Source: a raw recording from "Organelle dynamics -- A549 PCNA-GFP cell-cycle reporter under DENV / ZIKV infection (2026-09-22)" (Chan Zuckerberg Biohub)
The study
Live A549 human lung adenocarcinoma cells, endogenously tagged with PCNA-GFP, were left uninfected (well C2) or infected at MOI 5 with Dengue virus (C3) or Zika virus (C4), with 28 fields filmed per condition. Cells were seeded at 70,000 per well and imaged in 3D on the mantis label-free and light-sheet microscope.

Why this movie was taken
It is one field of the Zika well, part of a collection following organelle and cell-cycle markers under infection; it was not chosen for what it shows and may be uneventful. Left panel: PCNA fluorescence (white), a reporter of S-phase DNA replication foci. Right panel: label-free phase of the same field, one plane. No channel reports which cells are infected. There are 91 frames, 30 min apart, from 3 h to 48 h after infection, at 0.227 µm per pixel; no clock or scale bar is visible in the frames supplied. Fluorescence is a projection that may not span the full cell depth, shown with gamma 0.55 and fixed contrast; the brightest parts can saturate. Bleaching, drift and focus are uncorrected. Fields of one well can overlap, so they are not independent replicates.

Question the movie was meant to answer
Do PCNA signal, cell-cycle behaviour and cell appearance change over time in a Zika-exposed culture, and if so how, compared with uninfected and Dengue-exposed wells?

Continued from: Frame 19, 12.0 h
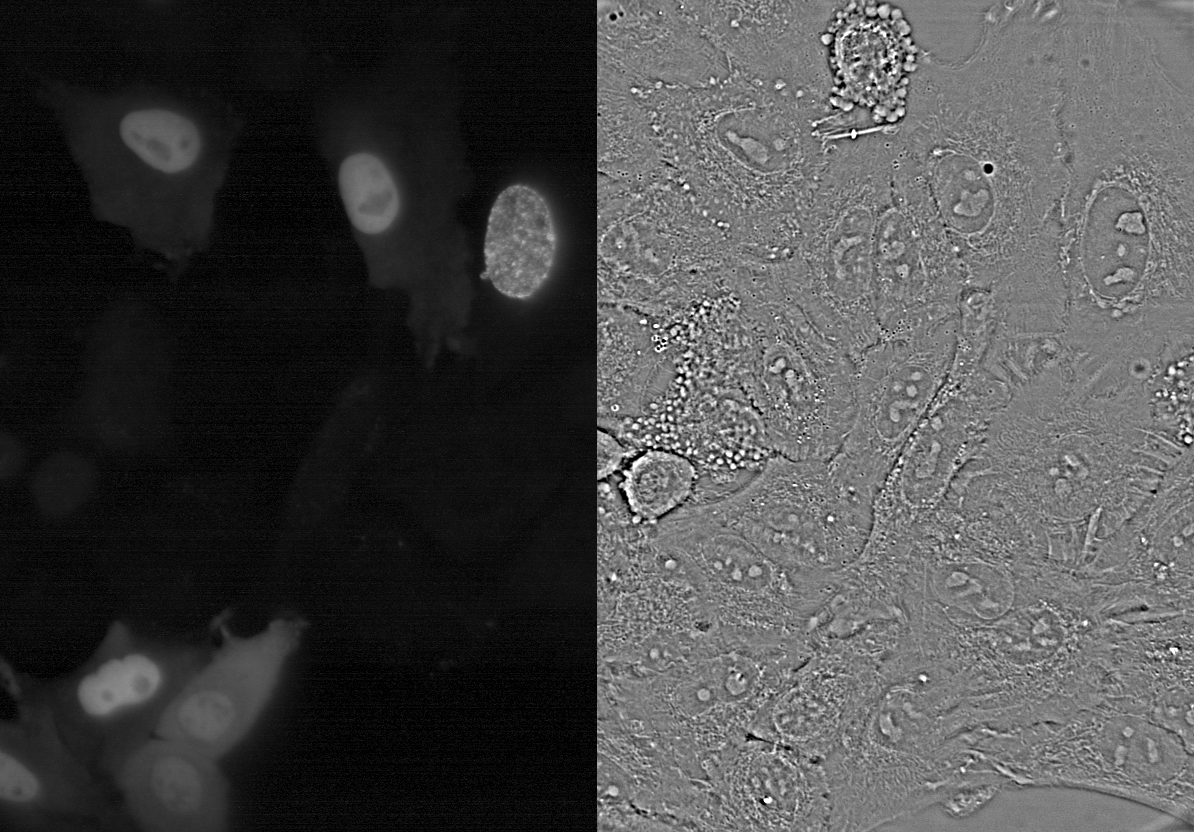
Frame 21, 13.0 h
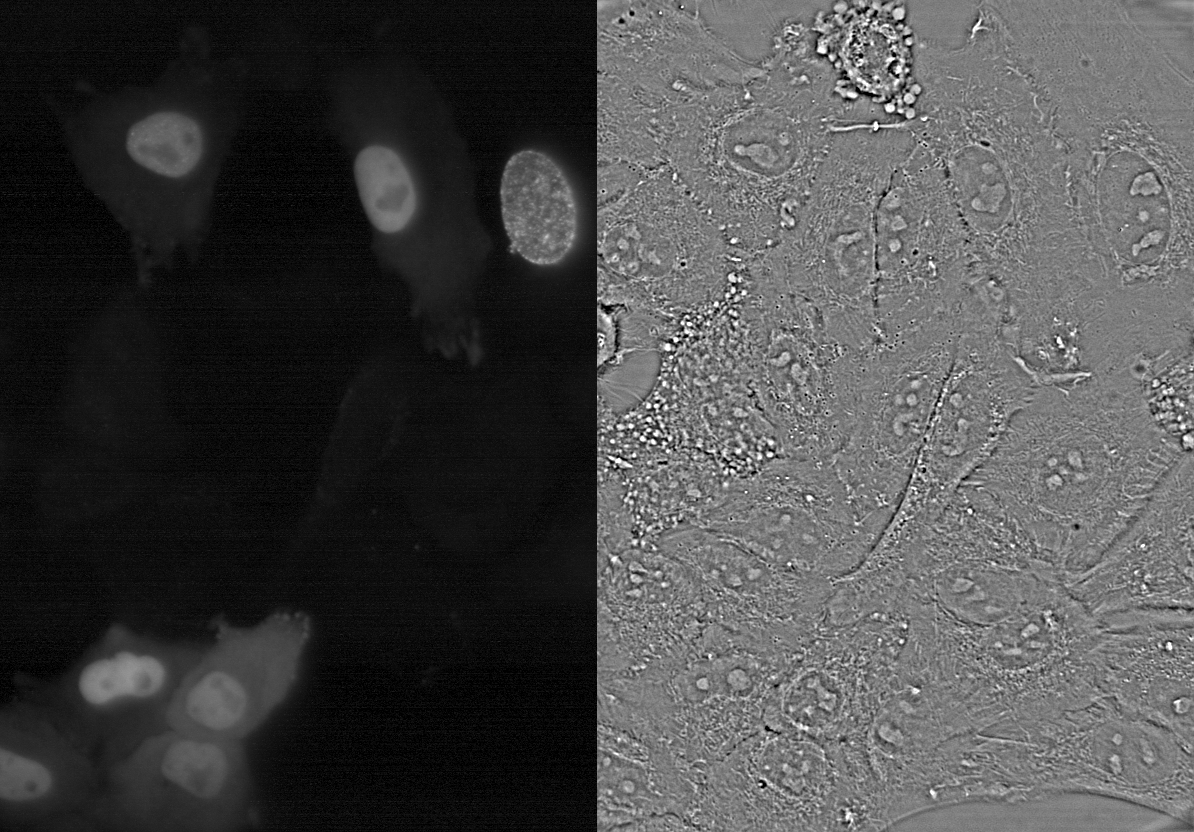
The newest bright daughters, at the lower left, are rebuilding interphase nuclei and entering G1. Between 12.0 and 13.0 h PCNA becomes clearly enriched in both nuclei over the cytoplasm and nucleolar gaps sharpen, consistent with ongoing import through re-formed envelopes. This repeats the earlier pair's recovery at a similar pace. The rounded dim-PCNA pair on the left respreads by 12.5 h, supporting its reading as daughters.

The right-hand cell remains in mid-S, with patches inside and along the nuclear rim; it has now replicated for over 9 h. The upper daughters still lack clear foci. The left one looks slightly mottled at 13.0 h, which could precede S entry but is too faint to call. The older lower-left pair has stayed focus-free for 10 h, suggesting a long G1 or quiescence.

At the left edge, a cell draws back by 12.5 h, leaving fibres across exposed substrate, perhaps rounding for mitosis. The right upper daughter extends a lamella toward the open substrate; its tip is a round, granular patch at 12.5 h that carries some of the cell's cytoplasmic PCNA and crumples back by 13.0 h. This is probably actin-driven ruffling of a spreading G1 cell, not a dying cell.

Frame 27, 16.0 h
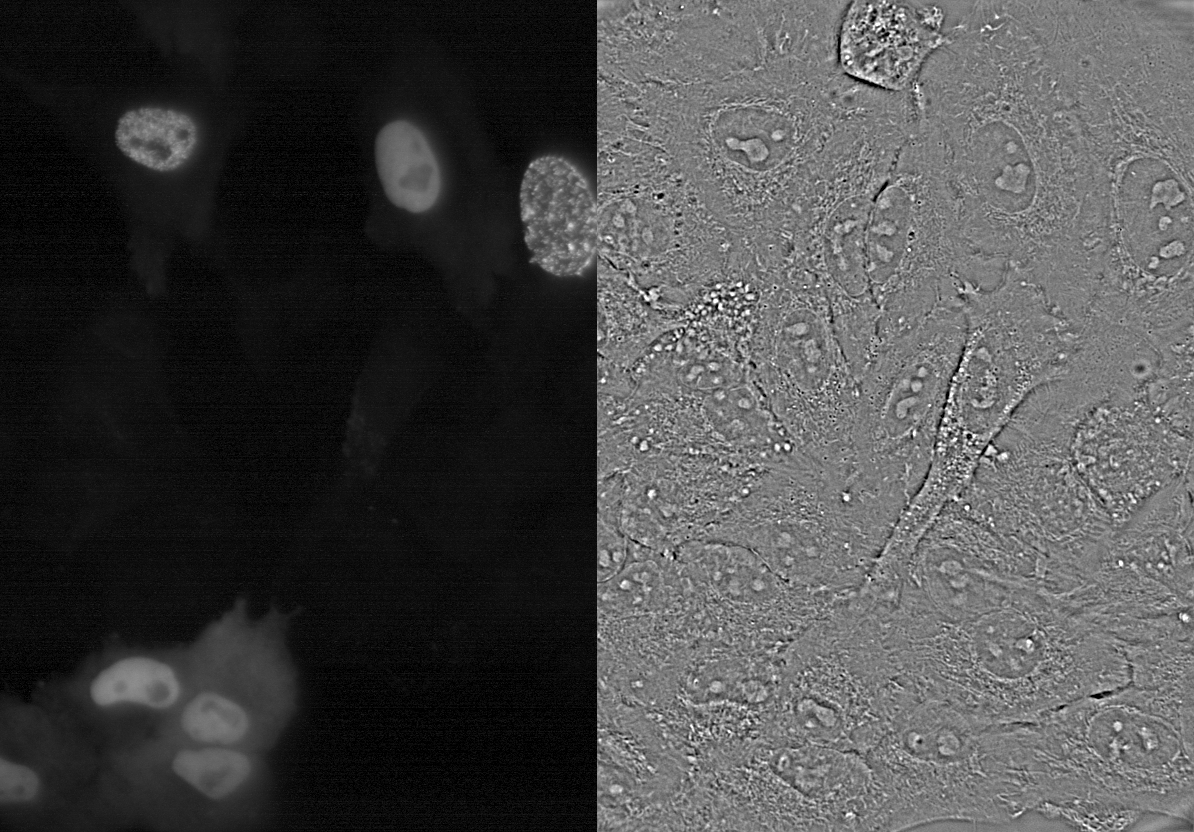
The upper-left daughter leaves G1 and starts a new S phase. The mottling at 13.0 h becomes distinct PCNA foci by 13.5 h and stays punctate to 16.0 h, so clamps are probably loading onto newly fired origins. This cell was born at about 7.5 h, giving it a G1 of roughly 6 h. Its sister keeps smooth nuclear PCNA around its nucleoli and remains in G1, so sisters of one division have diverged, as unequal inherited growth signals or CDK inhibitor levels could produce.

The right-hand cell's foci become brighter, coarser and more separate, including along the nuclear rim. It is probably moving toward late S after more than 12 h of replication, slow but progressing. The lower-left cells remain focus-free.

Two dim cells on the right round up, at 13.5 and 15.0 h, and flatten again quickly, probably through mitosis, though I cannot resolve their daughters. The long-blebbed cell at the sheet's edge loses its large blebs from about 15.0 h and becomes a compact, granular body with a smooth, taut lower border. Withdrawn blebs mean either a condensing corpse or a cortex that has regained its grip on the membrane, and this stage does not decide between them. Replication entry continues at 16 h, in cells of unknown infection status.

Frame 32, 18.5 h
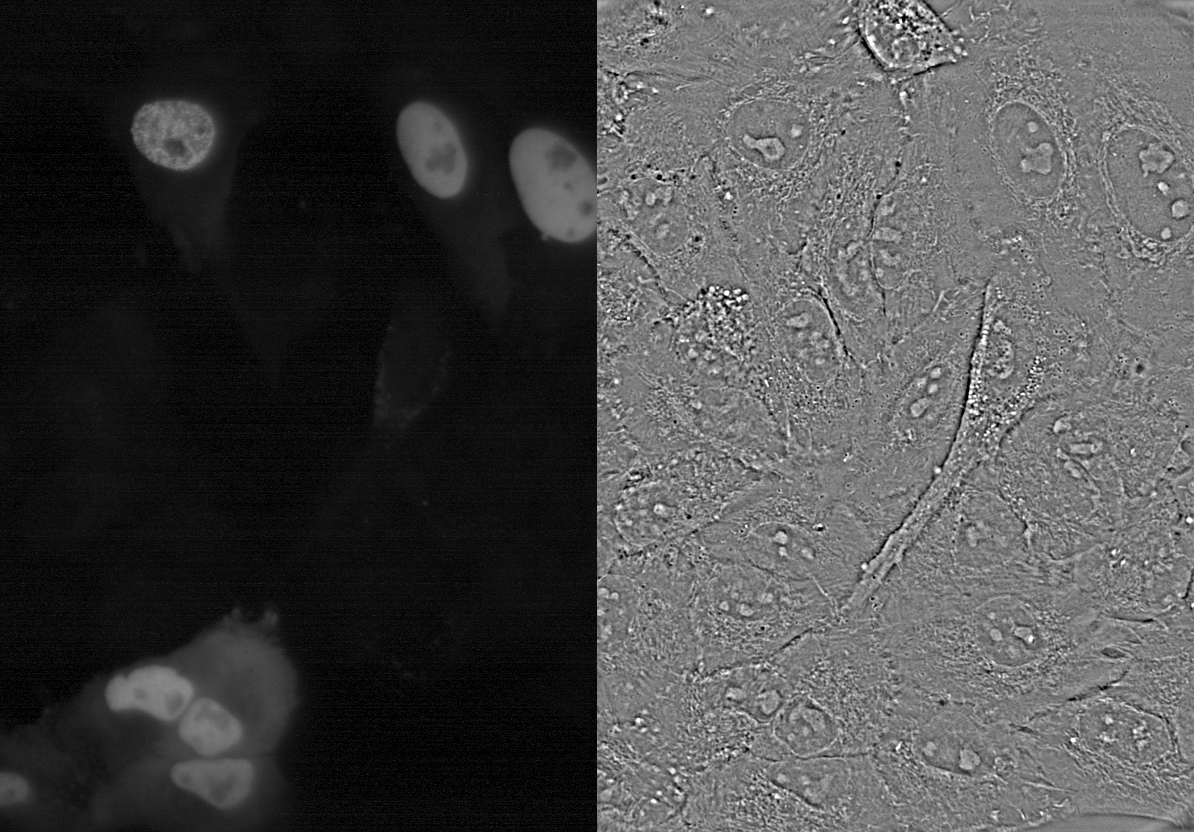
The right-hand cell completes its long S phase and enters G2. Its PCNA foci coarsen and brighten through 17.0 h, leave separate clusters by 17.5 h, several packed at one nuclear pole, and by 18.0 h give way to even signal around the nucleoli. The last heterochromatin probably finishes replicating there before the clamps are unloaded. Since foci appeared at about 3.5 h, this S phase lasted roughly 14 h, much of it spent in the early, fine-focus pattern; its final phase is as abrupt as in the two cells before it. The small PCNA-positive body still adjoins the nucleus.

The upper-left daughter keeps replicating in an enlarging nucleus, with foci forming a more uneven network. Its sister stays focus-free about 11 h after birth, strengthening their divergence. The lower-left cells also lack foci.

The right-side cell that rounded at 15.0 h flattens and regains distinct nucleoli. Why one S phase ran so long is unclear, since infection is unmarked.

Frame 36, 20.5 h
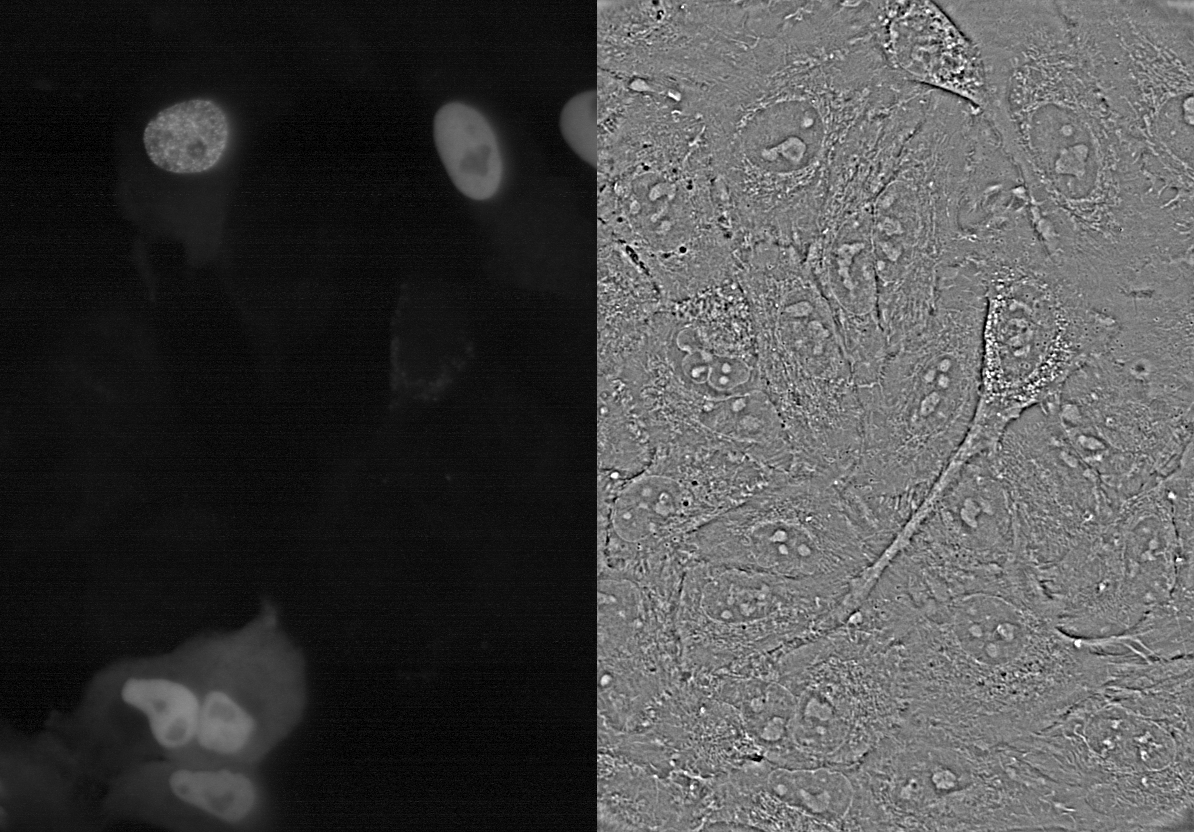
The right-hand cell stays in G2 and has not divided. Its PCNA remains even around the nucleoli from 18.0 to 20.5 h, so this G2 already exceeds 2 h, against 1 to 1.5 h in the two earlier cells. After a 14 h S phase, this may reflect checkpoint delay over unresolved replication damage, or simply a slower cycle. Its nucleus is now leaving the field, so we may miss the outcome.

The cell that blebbed at the sheet's edge for more than 10 h is alive. It keeps a visible nucleus, elongates from 19.5 h and by 20.5 h sends a long process over the sheet. The cell has therefore rebuilt its adhesions and cortex, so its blebbing was a reversible loss of spreading, not completed apoptosis.

The upper-left daughter keeps many foci, showing ongoing replication about 7 h after S entry. Its sister remains smooth, and the lower-left cells also lack foci.

An elongated cell in the centre broadens at its body while its long tail thins, and granules crowd around its nucleus. Faint puncta there lie outside the nucleus, so they are not replication foci. They were present in this cell at 3 h and in other dim cells too, which favours autofluorescent lysosomes gathering at the nucleus over structures newly made by infection. I see no clear mitosis.

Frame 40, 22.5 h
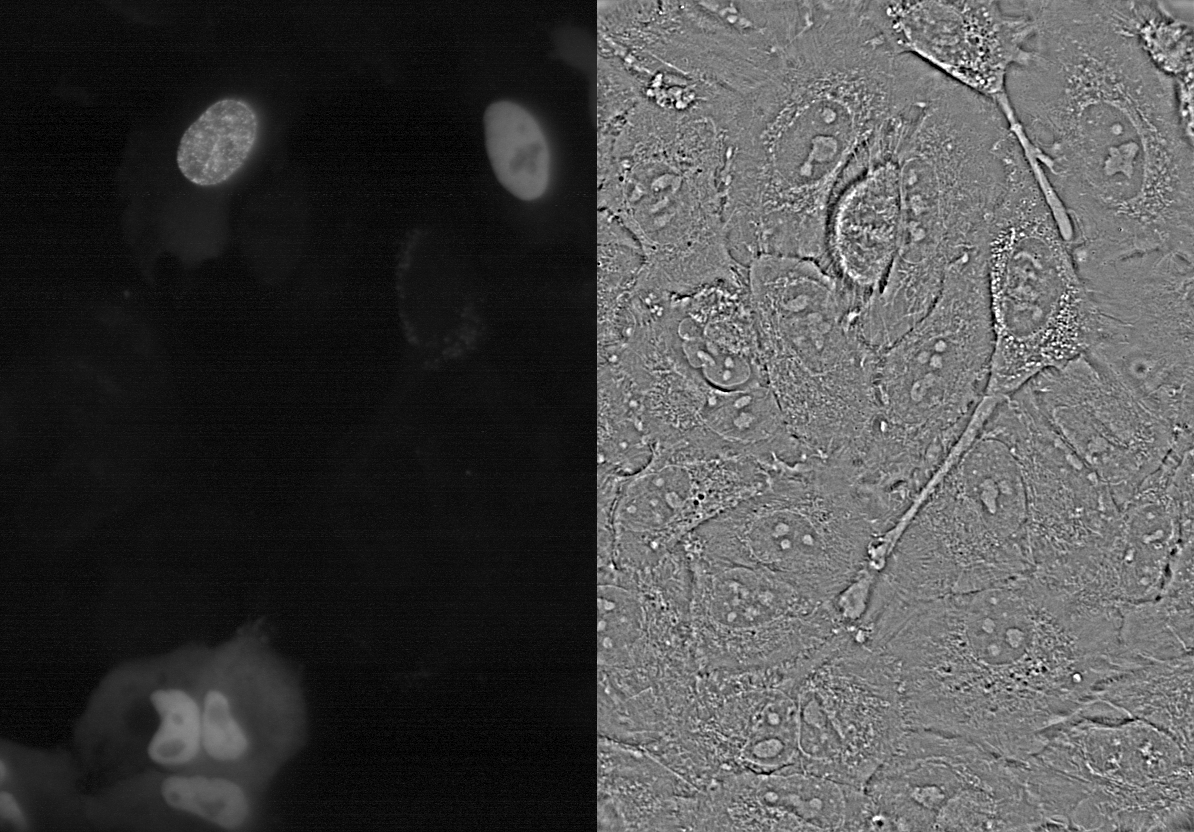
The upper-left daughter advances toward mid-S. Between 20.5 and 22.5 h its fine PCNA foci become a brighter, uneven network, with more signal along the nuclear rim. Replication is therefore probably shifting toward peripheral and perinucleolar chromatin, about 9 h after S entry. Its sister keeps smooth PCNA around its nucleoli about 15 h after birth, suggesting a long G1 or quiescence.

The lower-left cells also lack foci, but the older one is rearranging its cytoplasm. By 22.5 h a round zone about 7 µm wide beside its nucleus holds far less PCNA than the surrounding cytoplasm, and the nucleus curves around it. Packed membranes or organelles probably exclude the soluble clamp there. In A549 cells, Zika replication vesicles cluster on one side of the nucleus inside a microtubule cage (PMC13288479), so a viral compartment is possible; an enlarged Golgi region or a vacuole could look the same.

A dim-PCNA cell beside the replicating daughter, flat at 22.0 h, contracts by 22.5 h around a bar-like chromosome mass, so it has entered mitosis.

The G2 cell's nucleus leaves the field by 21.0 h. A contracted, granular cell then appears at that edge, but I cannot tell whether it is the same cell in mitosis or a stressed neighbour.

The central elongated cell keeps its perinuclear granules without collapsing. The formerly blebbed cell pulls in its new process while its body widens, as a crawling cell does.

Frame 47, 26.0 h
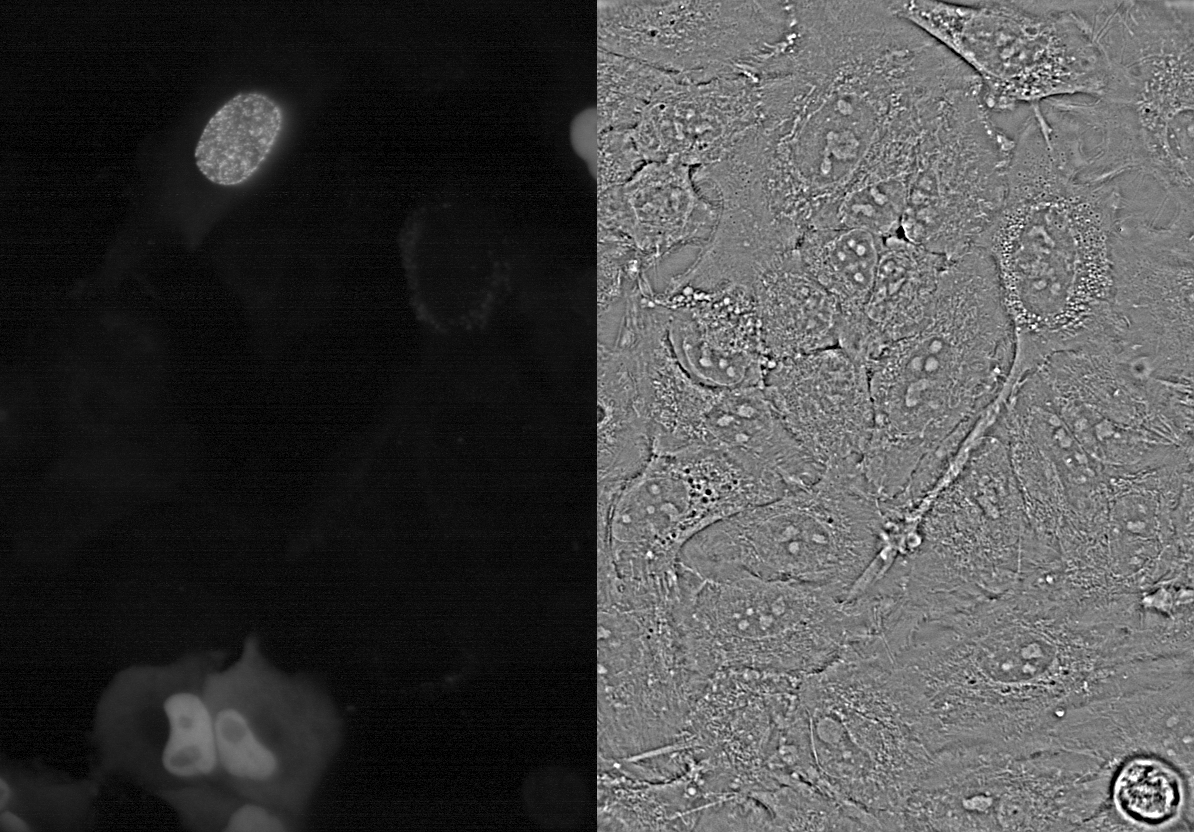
Dim-PCNA cells still divide at about a day. The contracted cell beside the replicating daughter divides, with two daughters side by side at 23.0 h and interphase nucleoli by 23.5 to 24.0 h. Its neighbour follows, losing its nucleoli at 24.5 h and becoming two respreading daughters by 25.0 h. At 25.5 h two more divisions are caught, one on the upper left as a rounded pair and one in the centre as a pinched dumbbell with a separated chromosome mass in each half. Both are respreading by 26.0 h, so mitotic exit is fast.

The replicating daughter's network resolves into many brighter, discrete foci, some along the nuclear rim. It is still probably in mid-S after about 12.5 h, another long S phase, of unknown cause. Its sister, drifting out of view, and the lower-left pair remain focus-free; the older of that pair keeps its PCNA-poor zone and curved nucleus.

The formerly blebbed cell at the upper edge retracts its process and stays spread, consistent with migration. The central cell keeps its tail, but vesicles and extranuclear puncta now surround its nucleus more completely; lysosomes or lipid droplets are likeliest, though infection-linked remodelling is possible.

At the lower right, a cell contracts at 23.5 h, is a mass of blebs at 24.0 h, and shrinks to a round, granular body by 25.0 h without producing daughters. It is probably dying by apoptosis.

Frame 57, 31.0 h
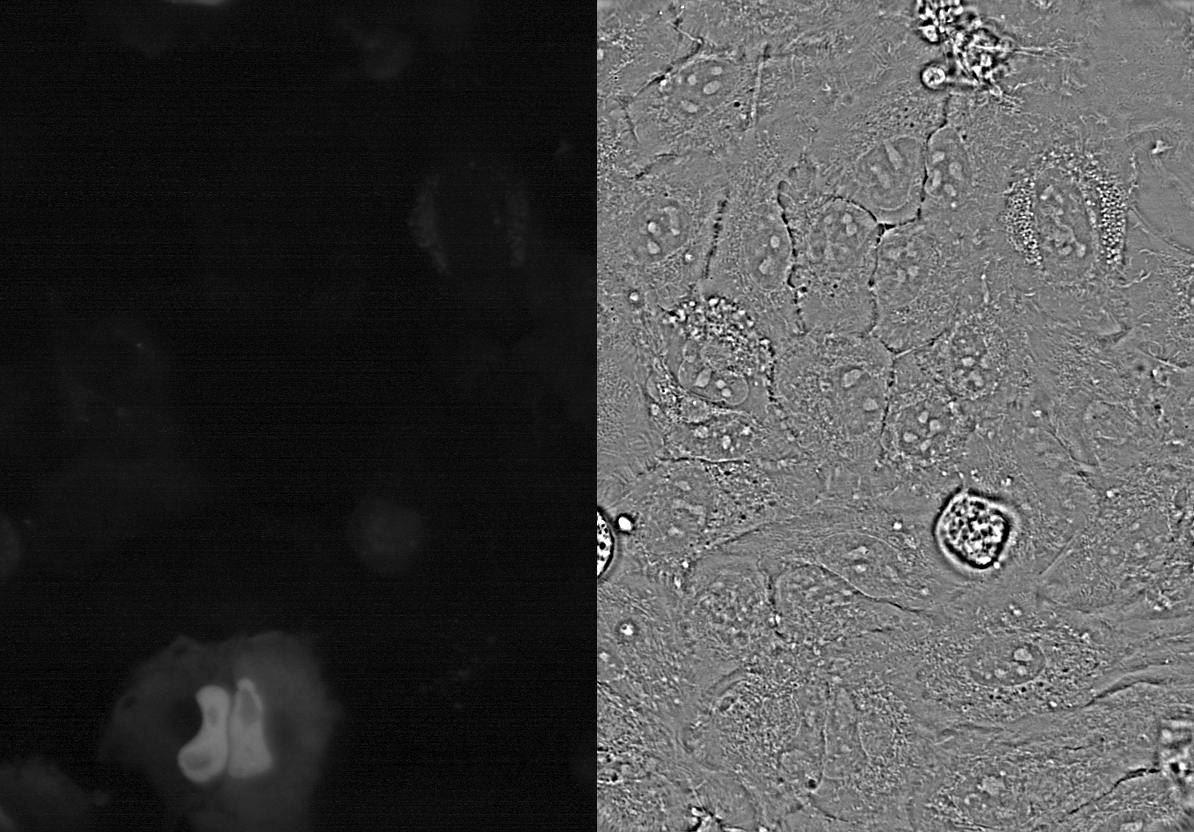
Death becomes more prominent, while division continues. At 27.5 h a flat cell near the centre is suddenly a cluster of blebs, then condenses into a compact granular body with faint diffuse fluorescence. This resembles apoptosis, in which caspase-driven actomyosin contraction causes blebbing. The once-blebbed cell at the upper edge, which had recovered and migrated, is still spread at 30.0 h and collapses by 30.5 h, this time without respreading by 31.0 h. The lower-right round cell never respreads and becomes irregular, favouring death. Apoptosis of A549 cells about 48 h after high-dose Zika infection has been reported (discussed in PMC7349056), but I cannot link these deaths to infection.

The tailed cell loses its tail by 27.5 h but survives; its vesicles and extranuclear puncta gather into two crescents beside the nucleus.

The replicating daughter's foci coarsen, probably toward late S, as it leaves the field some 16 h after S entry. The lower-left pair remains focus-free, and by 31.0 h both nuclei are hollowed on their outer sides around rounded, granular, PCNA-poor or diffuse cytoplasm. A juxtanuclear viral compartment could push nuclei this way, but so could swollen organelles.

Two divisions occur at 29.0 to 29.5 h: a spindle-shaped central cell contracts and gives two daughters, which re-form nucleoli by 30.5 h, and a rounded pair below them respreads by 31.0 h.

